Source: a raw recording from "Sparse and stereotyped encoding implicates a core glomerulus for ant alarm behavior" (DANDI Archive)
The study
The authors image odour-evoked calcium signals in the antennal lobe, the brain's first smell centre, of living clonal raider ants (Ooceraea biroi). They ask how alarm pheromones are represented across its glomeruli and how alike this is between individuals. Ants received alarm pheromones, general odorants or paraffin oil (negative control).

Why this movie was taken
It is one of many trials in the unilateral alarm pheromone set, and was not chosen for what it shows. A transgenic worker, 97-104 days into adulthood, expresses GCaMP6s in olfactory sensory neurons, whose axons end in the glomeruli; brighter means higher calcium. The alarm pheromone 4-methyl-3-heptanone (3%) is given from 2.3 to 7.3 s. Right antennal lobe, two-photon; up is lateral, right anterior, though the picture may be rotated or mirrored. Left: fluorescence, dim planes brightened. Right: rise over the first two volumes, black 0% or less to white +150%; falls are not shown. Each frame is a maximum projection of 8 of 33 planes (35-140 µm deep), so depth is lost. 40 frames, about 1.2 s apart, 0-47.18 s; 0.385 µm per pixel. Sideways movement was corrected; depth drift and bleaching were not, and movement can cause speckle, patches or bright edges at right. No glomerulus is labelled.

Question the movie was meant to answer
Does fluorescence in the antennal lobe change around the odour pulse and, if so, where, when and for how long?

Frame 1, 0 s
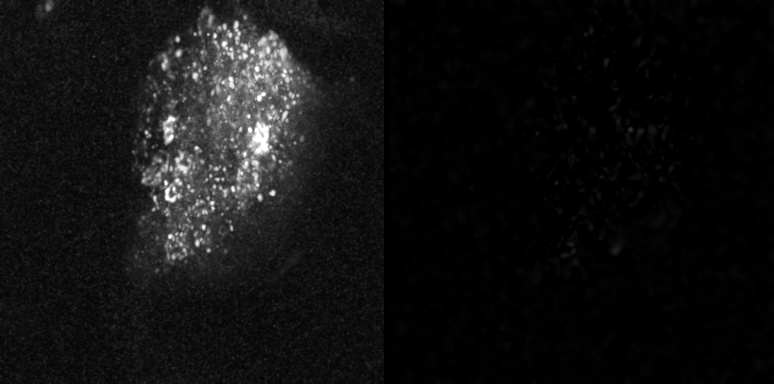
The antennal lobe is the ant's first smell centre. Odorant binds receptors on olfactory sensory neurons in the antenna, and their spikes travel along axons into glomeruli, where arriving spikes open calcium channels in the terminals and transmitter passes to projection neurons and local interneurons. In insects generally, neurons sharing a receptor converge on one glomerulus, so an odour's identity is written in which glomeruli fill with calcium; clonal raider ants have around 500. Here GCaMP6s sits in the sensory axons, so the movie reads the lobe's input and not its output. The experiment asks which of these inputs 4-methyl-3-heptanone recruits, and for how long.

The lobe is now at rest, with the pheromone still 2.3 s away. Resting fluorescence already outlines the innervated neuropil against dark surrounding brain, with a few strong patches and ring-like profiles that may be heavily labelled glomeruli. The many fine bright grains could be axonal swellings, but in a worker this old they may equally be indicator aggregates or autofluorescent granules, so brightness alone does not mean activity. The rise map holds only faint scattered flecks, with no glomerulus-sized signal; because this volume helps define the baseline, that near-darkness is partly built in and cannot exclude steady spontaneous firing.

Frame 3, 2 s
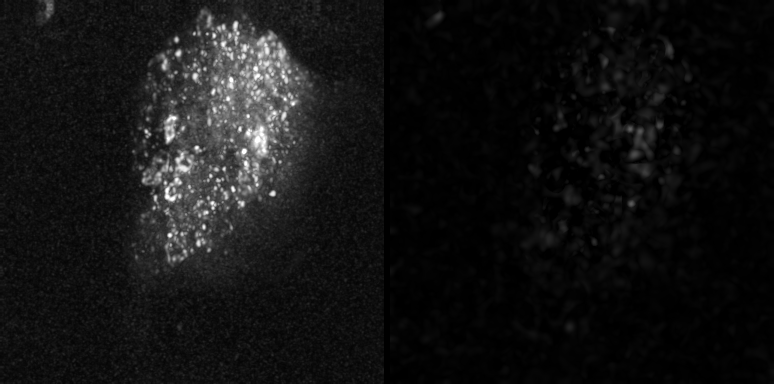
The sensory axons show no convincing pheromone response yet. This volume begins at about 2.4 s, as the odour pulse starts, and odour must still reach the antenna, bind receptors and drive spikes before terminal calcium can climb.

The rise map does brighten faintly over much of the lobe, most in a patch beside the strongest resting cluster, but tissue movement is the likelier cause. That cluster looks dimmer in raw fluorescence, the ring-like profiles across the lobe have sharpened, and a detached structure outside the lobe brightened too, as if the brain had shifted slightly in depth. The patch is also cut by a sharp dark line, unlike a filling glomerulus. Weak spontaneous or very early evoked firing remains possible. This is also the first volume outside the baseline pair, so some of the extra speckle is expected. A real response should grow and hold glomerulus-sized shapes in the next volumes.

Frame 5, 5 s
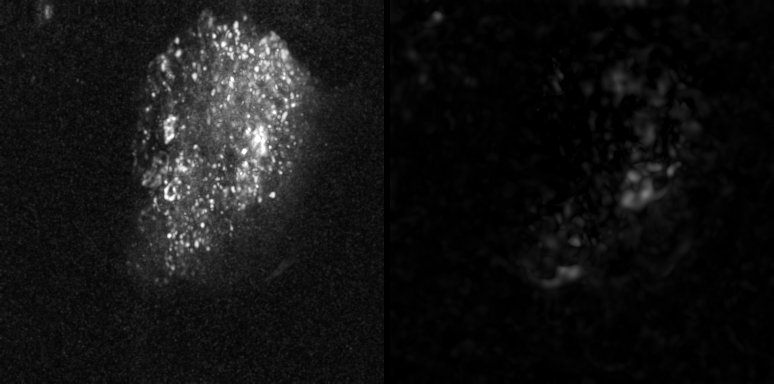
The sensory axons of one or a few glomeruli may now be starting to respond, about 2.5 s into the pulse, though the lobe has also moved. By 5 s a tight group of rounded, glomerulus-sized patches brightens along its anterior-medial margin (if the stated orientation holds). The part at the medial end of the strongest resting cluster is the most credible, because raw fluorescence there climbs about 10% relative to the rest of the lobe between 4 and 5 s. Calcium entering the terminals of a few receptor types could produce this, since GCaMP6s integrates spikes over hundreds of milliseconds.

Tissue movement competes strongly for the larger, more medial part of the group, where a faint signal already flickered at 1 s, before the odour. One ring-like profile fades from raw fluorescence, the grains rearrange, and a faint streak outside the lobe, present at rest, lost at 2 s and back at 4 s, remains. The crescent at the medial tip coincides with dim neuropil reaching further out, so it is probably displacement. Two spots near that tip at 4 s had gone by 5 s, too brief to call activity.

The patch at the strongest resting cluster persisted at 4 s and dips only slightly at 5 s, so weak calcium and displacement both remain possible there. Persistence in one place through further shifts would favour calcium.

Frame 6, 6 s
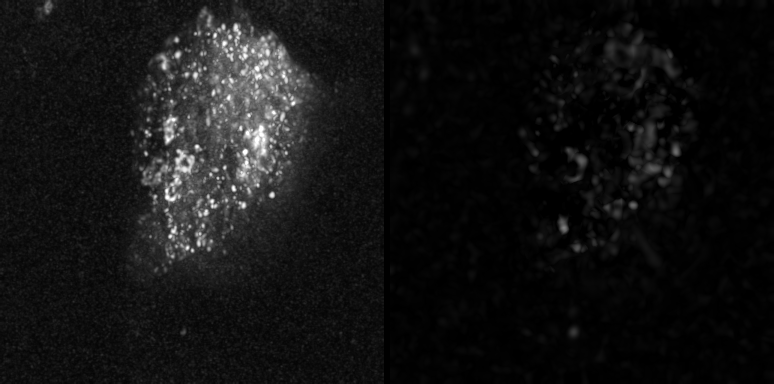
Terminals at the medial end of the strongest resting cluster may still be responding while the odour is on. By 6 s a small elongated patch stays raised there, and raw fluorescence in that place keeps the gain it made at 5 s relative to the rest of the lobe. Receptor neurons still being driven would hold terminal calcium up like this, but two volumes cannot settle it.

The rest of the 5 s group on the anterior-medial margin has mostly gone, leaving small scattered spots in slightly different places. GCaMP6s usually fades over a second or more, so that near-complete loss in one volume makes displacement the likelier cause there.

Movement has other signs. A ring-like profile that had faded from raw fluorescence at 5 s is back, and its rise is only a partial arc, as expected from a bright structure shifting against its baseline position. The medial crescent has vanished, and a spot has appeared well outside the lobe, where no labelled terminals are evident. The brain has probably moved again in depth, so weak evoked calcium elsewhere could be hidden beneath these changes.

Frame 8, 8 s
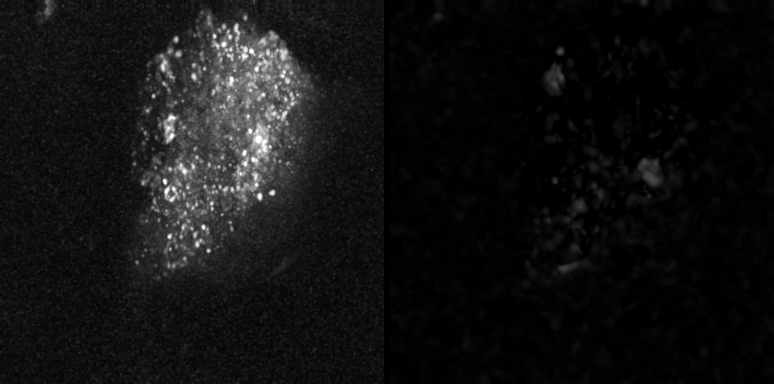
Terminals of about one glomerulus are probably carrying raised calcium as the pheromone pulse ends. At 7 s, about when odour stops, the small patch at the medial end of the strongest resting cluster broadens into a mottled one, and by 8 s it is a compact shape in the same place. Raw fluorescence there has run ahead of the rest of the lobe since 5 s, so the rise began with odour still on. In another 3% trial of this ant, the same part of the lobe brightened as the odour arrived, which makes a pheromone response likelier. Lingering odour, continued firing and slow GCaMP6s decay could all make it outlast the pulse.

Movement continues. By 8 s one ring-like profile has again faded from raw fluorescence, the grains have rearranged, and a streak outside the lobe and a bright medial edge have returned, much as at 5 s. The cluster patch holds its place through that change, which favours calcium over displacement. A second patch, on the posterior-lateral margin, grows from a thin sliver at 7 s to a rounded profile just as these structures shift, so it is weaker evidence. Most of the lobe shows no coherent rise.

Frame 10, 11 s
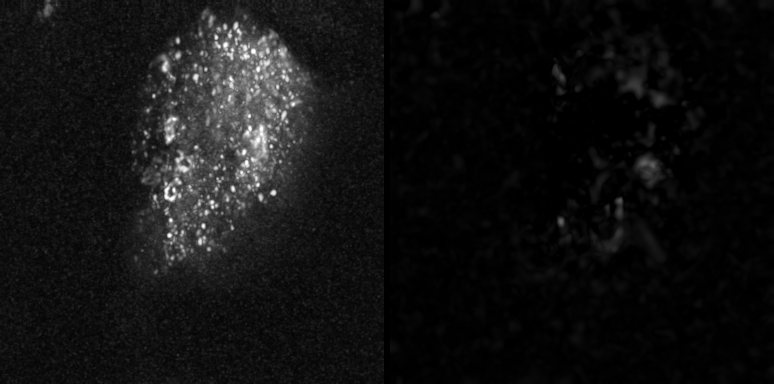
Terminals at the medial end of the strongest resting cluster stay raised about 3.5 s after the pheromone ended, and this is probably a pheromone response. Their patch, roughly 9 µm across, looks brightest at 10 s and dimmer at 11 s. Its raw fluorescence relative to the rest of the lobe stays about 10-15% above rest from 7 s onward, so a plateau fits better than a late peak. Lingering odour or slow receptor deactivation could sustain firing this long. In another 3% trial of this ant, the same place also stayed raised for several seconds after the pulse.

The tissue moves beneath this plateau. The detached structure outside the lobe brightens and fades, a broken ring of rise appears medially at 10 s, and by 11 s a ring-like profile has sharpened and the grains have rearranged, yet the patch keeps its place. The posterior-lateral patch behaves differently: it peaks at 10 s and collapses to a sliver by 11 s as these structures shift, which is abrupt for GCaMP6s and probably displacement. The diffuse lateral-anterior rise may be displacement too.

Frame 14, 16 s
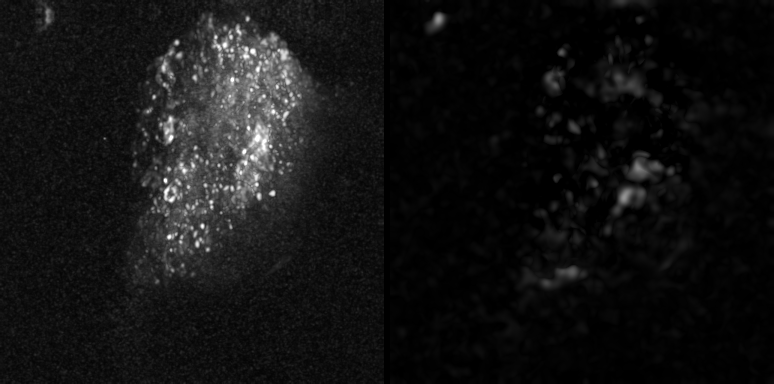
Terminals at the medial end of the strongest resting cluster are still raised over 8 s after odour offset, so calcium there is probably being sustained or is clearing only slowly. The patch changes from a dark-centred ring at 12 s to a lobed wedge at 13 s, perhaps because a slightly different depth of the same terminals is sampled. It nevertheless keeps its place and its excess over the surrounding neuropil, while the lobe as a whole loses about 13% of its starting fluorescence by 15 s, partly through bleaching. A lasting depth offset could also hold a patch, but it would have to survive shifts that make other structures come and go.

By 16 s the brain has probably shifted abruptly in depth. Speckle spreads across the lobe, the medial edge and detached outside structure brighten, and the outside streak returns in raw fluorescence, resembling 5 and 8 s. A new patch just medial to the cluster patch lies where the short-lived group brightened at 5 s, and the posterior-lateral patch rounds up again as at 8 and 10 s. Both return with the same tissue arrangement, so they are probably displacement rather than firing.

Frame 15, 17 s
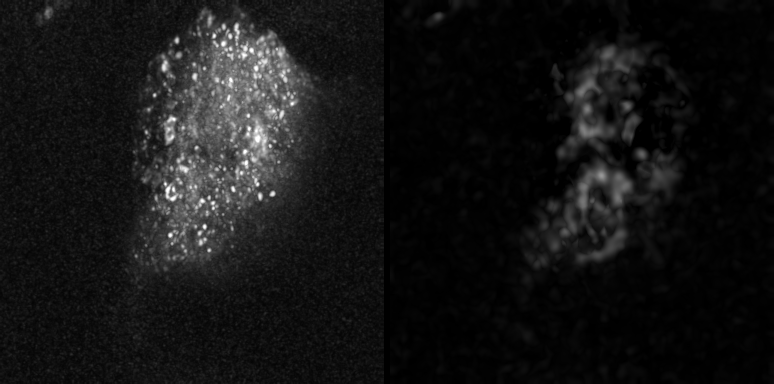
A broad rise, probably calcium, spreads through the lobe's sensory terminals almost 10 s after the pheromone ended. The lobe's raw fluorescence jumps about 12% in two volumes, mostly as haze filling in between the grains of the posterior and medial neuropil. Firing in many axons together would brighten neuropil in this way. The grains do not brighten with it, so stronger illumination is unlikely and many grains may be inert. An elongated posterior-medial spot and a posterior patch beside mid-lobe, both dark during the odour, rise most.

Depth movement alone explains this poorly, because the grain pattern still closely resembles the volume at 13 s, yet most of the lobe is brighter than it was then. Movement does shape the rise, which forms nested arcs and a dark-centred ring, as the medial tip draws in and the streak outside the lobe disappears.

The patch at the medial end of the strongest resting cluster loses its excess over the brightening neuropil, so its end cannot be timed cleanly. The broad rise comes too late for a direct pheromone response, and another 3% trial of this ant shows no such jump. Spontaneous synchronised firing or an unrecorded stimulus could cause it.

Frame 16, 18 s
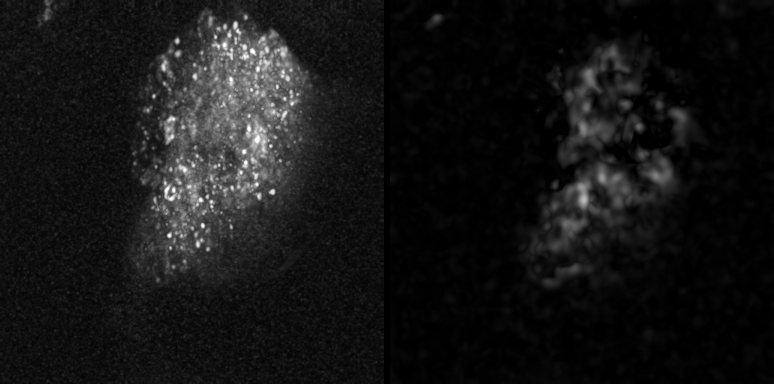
The broad rise persists in the sensory terminals about 11 s after the pheromone ended, probably as sustained calcium with tissue movement on top, and no separate pheromone pattern emerges from it. By 18 s the lobe's raw fluorescence holds the level it jumped to at 17 s. The elongated posterior-medial spot brightens further in place and the posterior patch beside mid-lobe holds, as continued firing or slow GCaMP6s decay would allow.

Movement accounts for the redrawn contours. The dark-centred ring and nested arcs have broken into a mottled rise, and the arc along the medial margin has given way to a short band further out, as the medial tip in raw fluorescence extends, narrows and loses grains on its anterior side. The streak outside the lobe is back and the detached structure has changed shape. A new crescent lies on the anterior edge, beside neuropil with no rise, which also suggests a shifted boundary. The anterior-medial patch strengthens amid this rearrangement, so its change is harder to assign.

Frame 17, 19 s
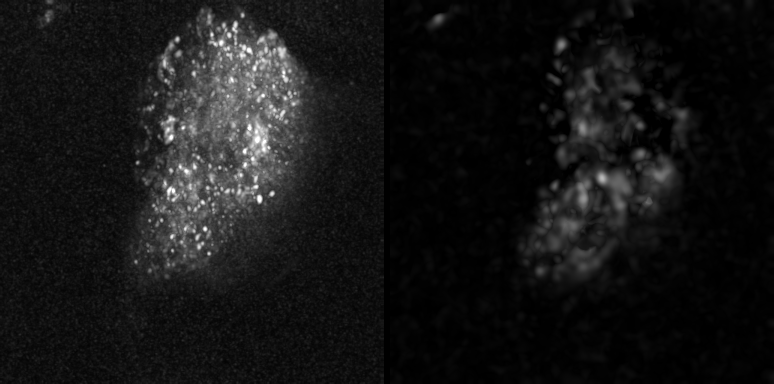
The broad rise continues in the sensory terminals at similar strength about 12 s after the pheromone ended, although the tissue has shifted again. By 19 s the grain pattern is unlike any earlier volume, yet the elongated posterior-medial spot, the posterior patch beside mid-lobe and the anterior-medial patch all hold their places. Slowly clearing or sustained calcium explains that better than tissue position does, because displaced structures should have moved with the grains. What drives it remains unknown, and nothing in its timing ties it to the odour.

Movement is clear elsewhere. A ring-like profile loses its dark centre in raw fluorescence, the medial tip becomes blunter, the streak outside the lobe fades again and speckle breaks out along the posterior-lateral margin as the anterior crescent dims. The brightest rise is a compact spot near the middle of the lobe, raised since 17 s and closer in size to a grain than to a glomerulus. It could be an active axonal swelling or a granule carried into the sampled planes.

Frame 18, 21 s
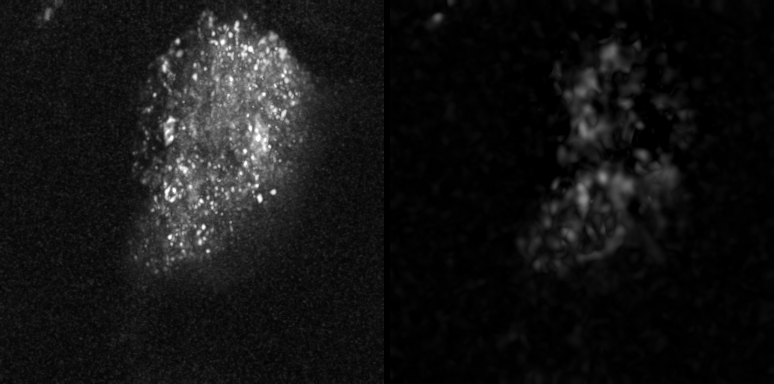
The broad rise still holds in the sensory terminals about 13 s after the odour ended, with raw fluorescence nearly unchanged, and no pheromone-linked pattern appears within it. By 21 s the elongated posterior-medial spot and the posterior patch beside mid-lobe keep their places and most of their strength although the grains have rearranged again. Continued firing, or calcium clearing slowly after the burst at 17 s, would both do this. The compact mid-lobe spot dims but stays put, so it was not a one-volume flash.

Other rises change unevenly. The anterior-medial patch flattens into a diffuse haze, which alone could be calcium clearing. However, the medial band thins to a narrow arc and speckle along the posterior-lateral margin largely disappears, while in raw fluorescence a posterior-medial ring-like profile regains its dark centre and the medial grains sharpen. Those changes together fit refocusing of tissue, so the haze's fading is weak evidence of activity.

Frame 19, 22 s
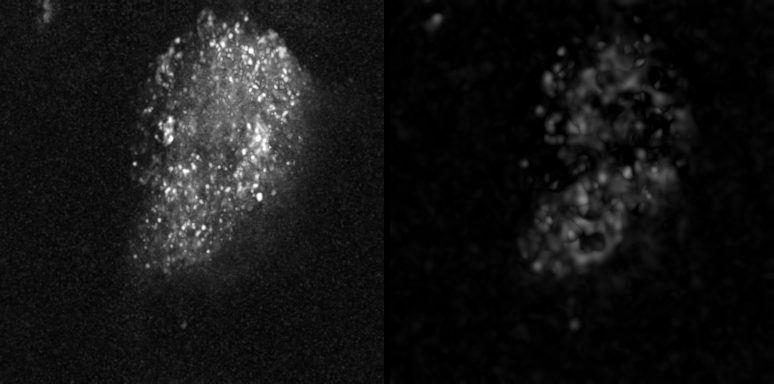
The broad rise is starting to fade locally in the sensory terminals about 15 s after the odour ended, while the lobe has probably slipped in depth again. The elongated posterior-medial spot, the posterior patch beside mid-lobe and the compact mid-lobe spot stay in place through this shift and dim, in both raw signal and rise, as slowly clearing calcium would. None of this is linked in time to the pheromone.

By 22 s the narrow medial arc has widened into a ring about 20 µm across around a dark core. Sensory axons often fill only a glomerulus's outer shell, so one active glomerulus could look like this. However, a similar ring appeared here at 10 s, before the broad rise, and other structures switch with it. In raw fluorescence the posterior-medial ring-like profile loses its dark centre and one of two bright grains on the anterior-medial edge all but vanishes. A lone spot appears beyond the medial tip and speckle returns along the posterior-lateral margin, so a displaced boundary explains the ring better.

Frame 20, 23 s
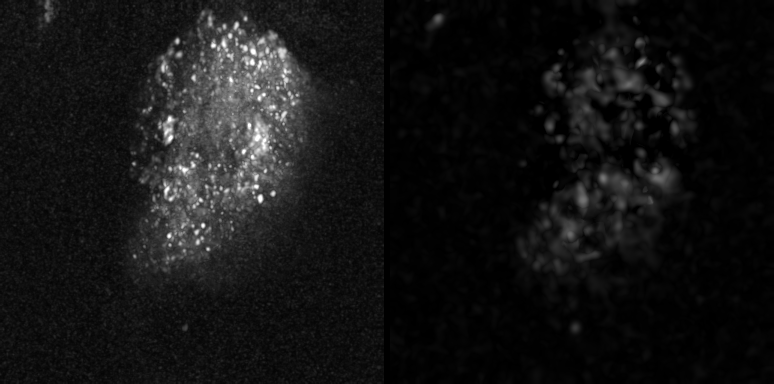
The broad rise is ebbing in the sensory terminals nearly 16 s after the odour ended, and the lobe has probably shifted slightly in depth again. The elongated posterior-medial spot holds its place and weakens with the lobe's overall raw fluorescence, as calcium clearing over many seconds would look; bleaching contributes too. No pheromone-linked response is visible.

By 23 s the medial ring has broken up, leaving a short band along its medial side and a diffuse rise on its posterior side, while its dark core has lost definition. Calcium clearing from one glomerulus should dim the whole shell in place over a second or more, so this uneven loss within one volume weakens the active-glomerulus reading I left open at 22 s. In raw fluorescence, the bright grain that vanished from the anterior-medial edge at 22 s has returned, as expected if tissue moves in and out of the sampled planes.

The anterior-medial patch stays raised, but a curved dark seam around its bright spot suggests a displaced structure more than a filling glomerulus.

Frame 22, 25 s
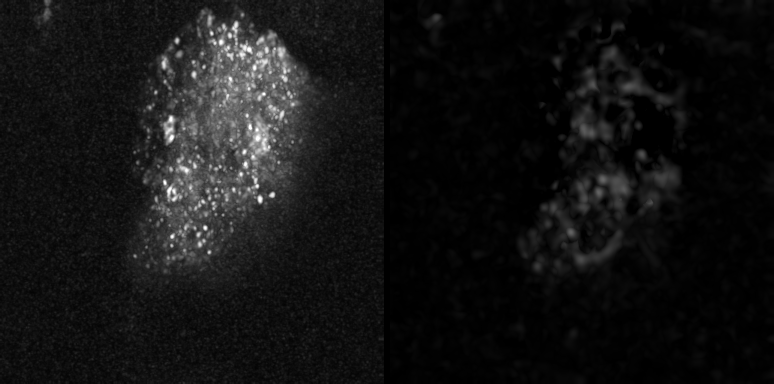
The broad rise continues to ebb in the sensory terminals almost 18 s after the odour ended, without any pheromone-linked response, while the lobe probably keeps moving in depth. The elongated posterior-medial spot breaks into smaller spots by 25 s, but the signal in its place declines smoothly from 23 s rather than disappearing. Slow calcium clearance there remains likely, with movement changing the spot's outline.

The medial ring lost at 23 s comes back at 24 s as an open arc and remains by 25 s, with its posterior side broken. Repeated firing in one glomerulus could do this, but a neuropil boundary moving in and out of the sampled planes would too. Displacement fits better, because by 25 s the spot beyond the medial tip vanishes, posterior-lateral speckle fades, the detached structure dims and fine grains rearrange in raw fluorescence.

The anterior-medial patch loses its bright spot and seam within one volume but keeps a diffuse rise, as part of the broader fading signal.

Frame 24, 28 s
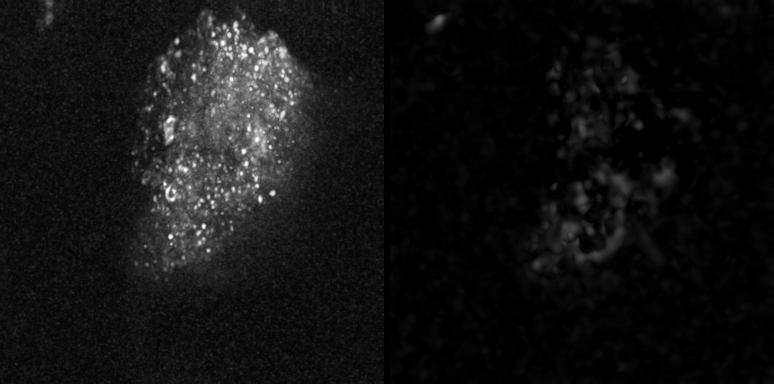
The broad rise keeps fading in the sensory terminals about 20 s after the odour ended, and the lobe is probably still moving in and out of the sampled planes. Signal in the elongated posterior-medial spot and the lobe as a whole goes on declining through these shifts, as slow calcium clearance and bleaching would do together. No pheromone-linked response is visible.

The medial arc almost disappears at 27 s and returns by 28 s with a similar outline around the same dark core. One glomerulus firing in bursts could rise again that fast, but GCaMP6s would usually leave more signal in place between bursts. In raw fluorescence, one of the two anterior-medial edge grains dims and recovers over the same volumes, and the posterior-medial ring-like profile regains its dark centre from 27 s. A boundary carried briefly out of the sampled planes therefore fits better.

By 28 s the rise over the lateral neuropil has faded and broken into small flecks, while the detached structure outside the lobe brightens. The anterior-medial patch outlasts the arc's disappearance and stays diffuse, consistent with the same slow fading.

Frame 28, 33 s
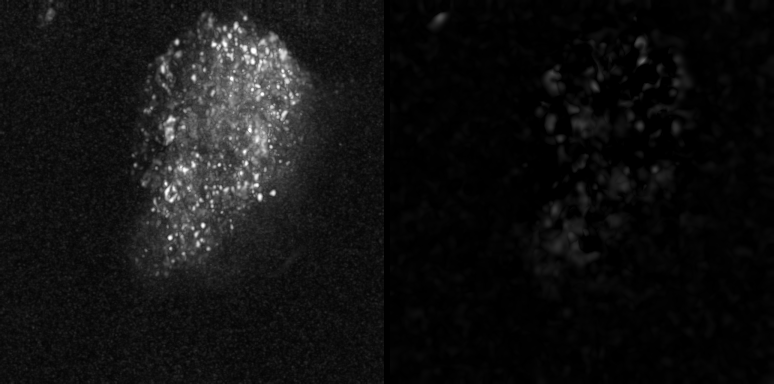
The broad rise has nearly cleared from the sensory terminals about 25 s after the odour ended. It built within two or three volumes, took about 7 s to halve from its strongest at 19 s and is small by 33 s. A prolonged burst followed by slow calcium clearance fits that course, though bleaching also lowers the signal. No pheromone-linked response is visible.

The lobe has probably jumped in depth again. The medial arc persists at 29 s, then is almost gone one volume later, and only a short, differently placed band lies near the medial tip by 33 s. Calcium clearing from one glomerulus should leave a dimmer arc in place for longer, so this again favours a boundary leaving the sampled planes.

By 33 s the remaining rise over the lateral neuropil breaks into grain-sized spots, densest near the lobe's margins. In raw fluorescence the anterior-medial outline draws in, the posterior-medial ring-like profile partly loses its dark centre and the grains blur and rearrange, so those spots are probably displaced grains. The anterior-medial patch and a diffuse patch between it and mid-lobe keep their places but weaken with the broad rise.

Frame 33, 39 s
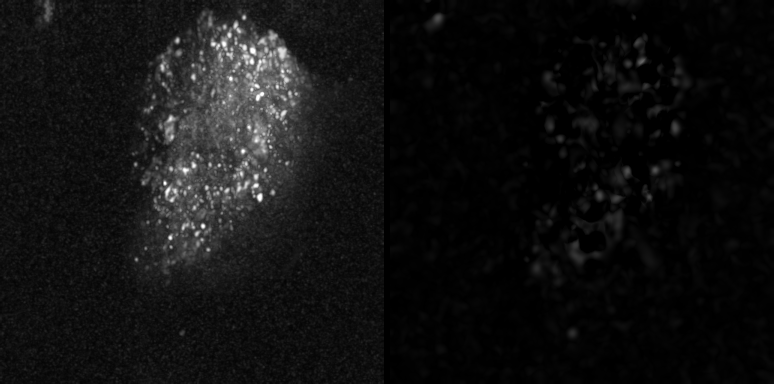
The sensory terminals show no pheromone-linked response about 31 s after the odour ended, and the lobe probably flips between at least two depths. The medial arc around the dark core returns at 36 s, is gone at 38 s and partly reforms by 39 s. A lone spot beyond the medial tip, outside the innervated neuropil, appears and vanishes in the same volumes, while the streak outside the lobe does the reverse, visible in raw fluorescence at 38 s but not at 36 or 39 s. One glomerulus firing in bursts would not switch structures outside the lobe, so this is among the clearest evidence that the arc is a boundary crossing the sampled planes.

A compact spot on the anterior-medial side brightens at 34 s and is gone one volume later, too brief for ordinary GCaMP6s decay and probably a displaced grain or boundary. The anterior-medial patch is now close to its level before the broad rise at 17 s, so its small changes, including a granular look by 39 s, are probably movement.

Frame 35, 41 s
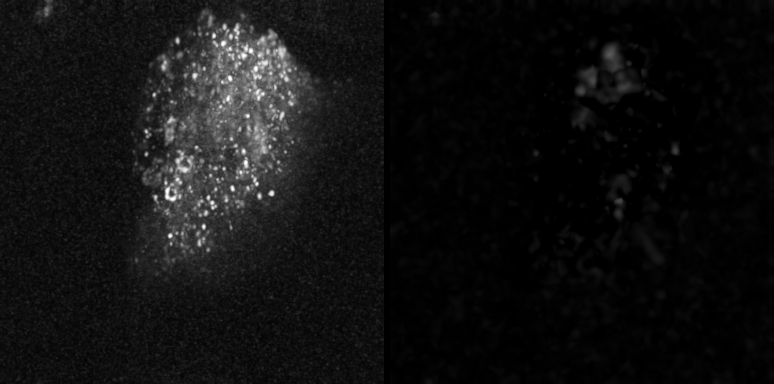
The lobe has probably moved through the sampled depth again about 34 s after the odour ended, while a local rise builds at its lateral end. By 40 s a rounded patch and a neighbouring oblique one brighten there, and by 41 s they form a group of roughly glomerulus-sized patches divided by dark seams. Holding position over two volumes makes them candidates for spontaneous firing in a few sets of sensory terminals, but they start far too late to be a direct pheromone response.

Displacement remains the likelier cause. In raw fluorescence, two posterior ring-like profiles show clear dark centres by 41 s and the medial grains rearrange. The detached structure's rise drops at 40 s, as the spot beyond the medial tip fades, and the medial arc breaks up by 41 s. The anterior-medial patch has mostly gone, as expected now that the broad rise has cleared, with a chain of small spots further from the anterior margin. The seams also suggest shifted boundaries; slow, in-place decay of the lateral group would favour calcium.

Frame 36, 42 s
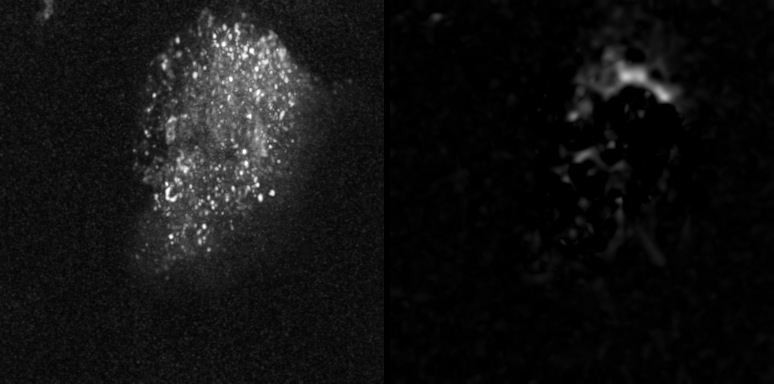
A bright, continuous arch replaces the separate lateral patches about 35 s after the pheromone ended, too late for a direct response from the sensory terminals. By 42 s it runs roughly 40 µm along the lateral neuropil, skirts round dark gaps and borders a wide area with no rise, while the outermost lateral patch has mostly faded. Such a smooth edge against a blank area suggests a boundary displaced within one of the sampled planes.

A jump of the whole lobe is less likely. The grain pattern changes little from 41 s, although one posterior ring-like profile loses its dark centre and the other opens into a hook. Raw projected fluorescence in the arch rises only about 2%, so the arch probably lies in a single dim plane, where a small absolute change gives a large relative one.

Sensory axons firing together in the shells of adjacent glomeruli could also outline the gaps, so a late spontaneous burst remains possible. Slow decay in place would favour calcium, and abrupt loss would favour displacement.

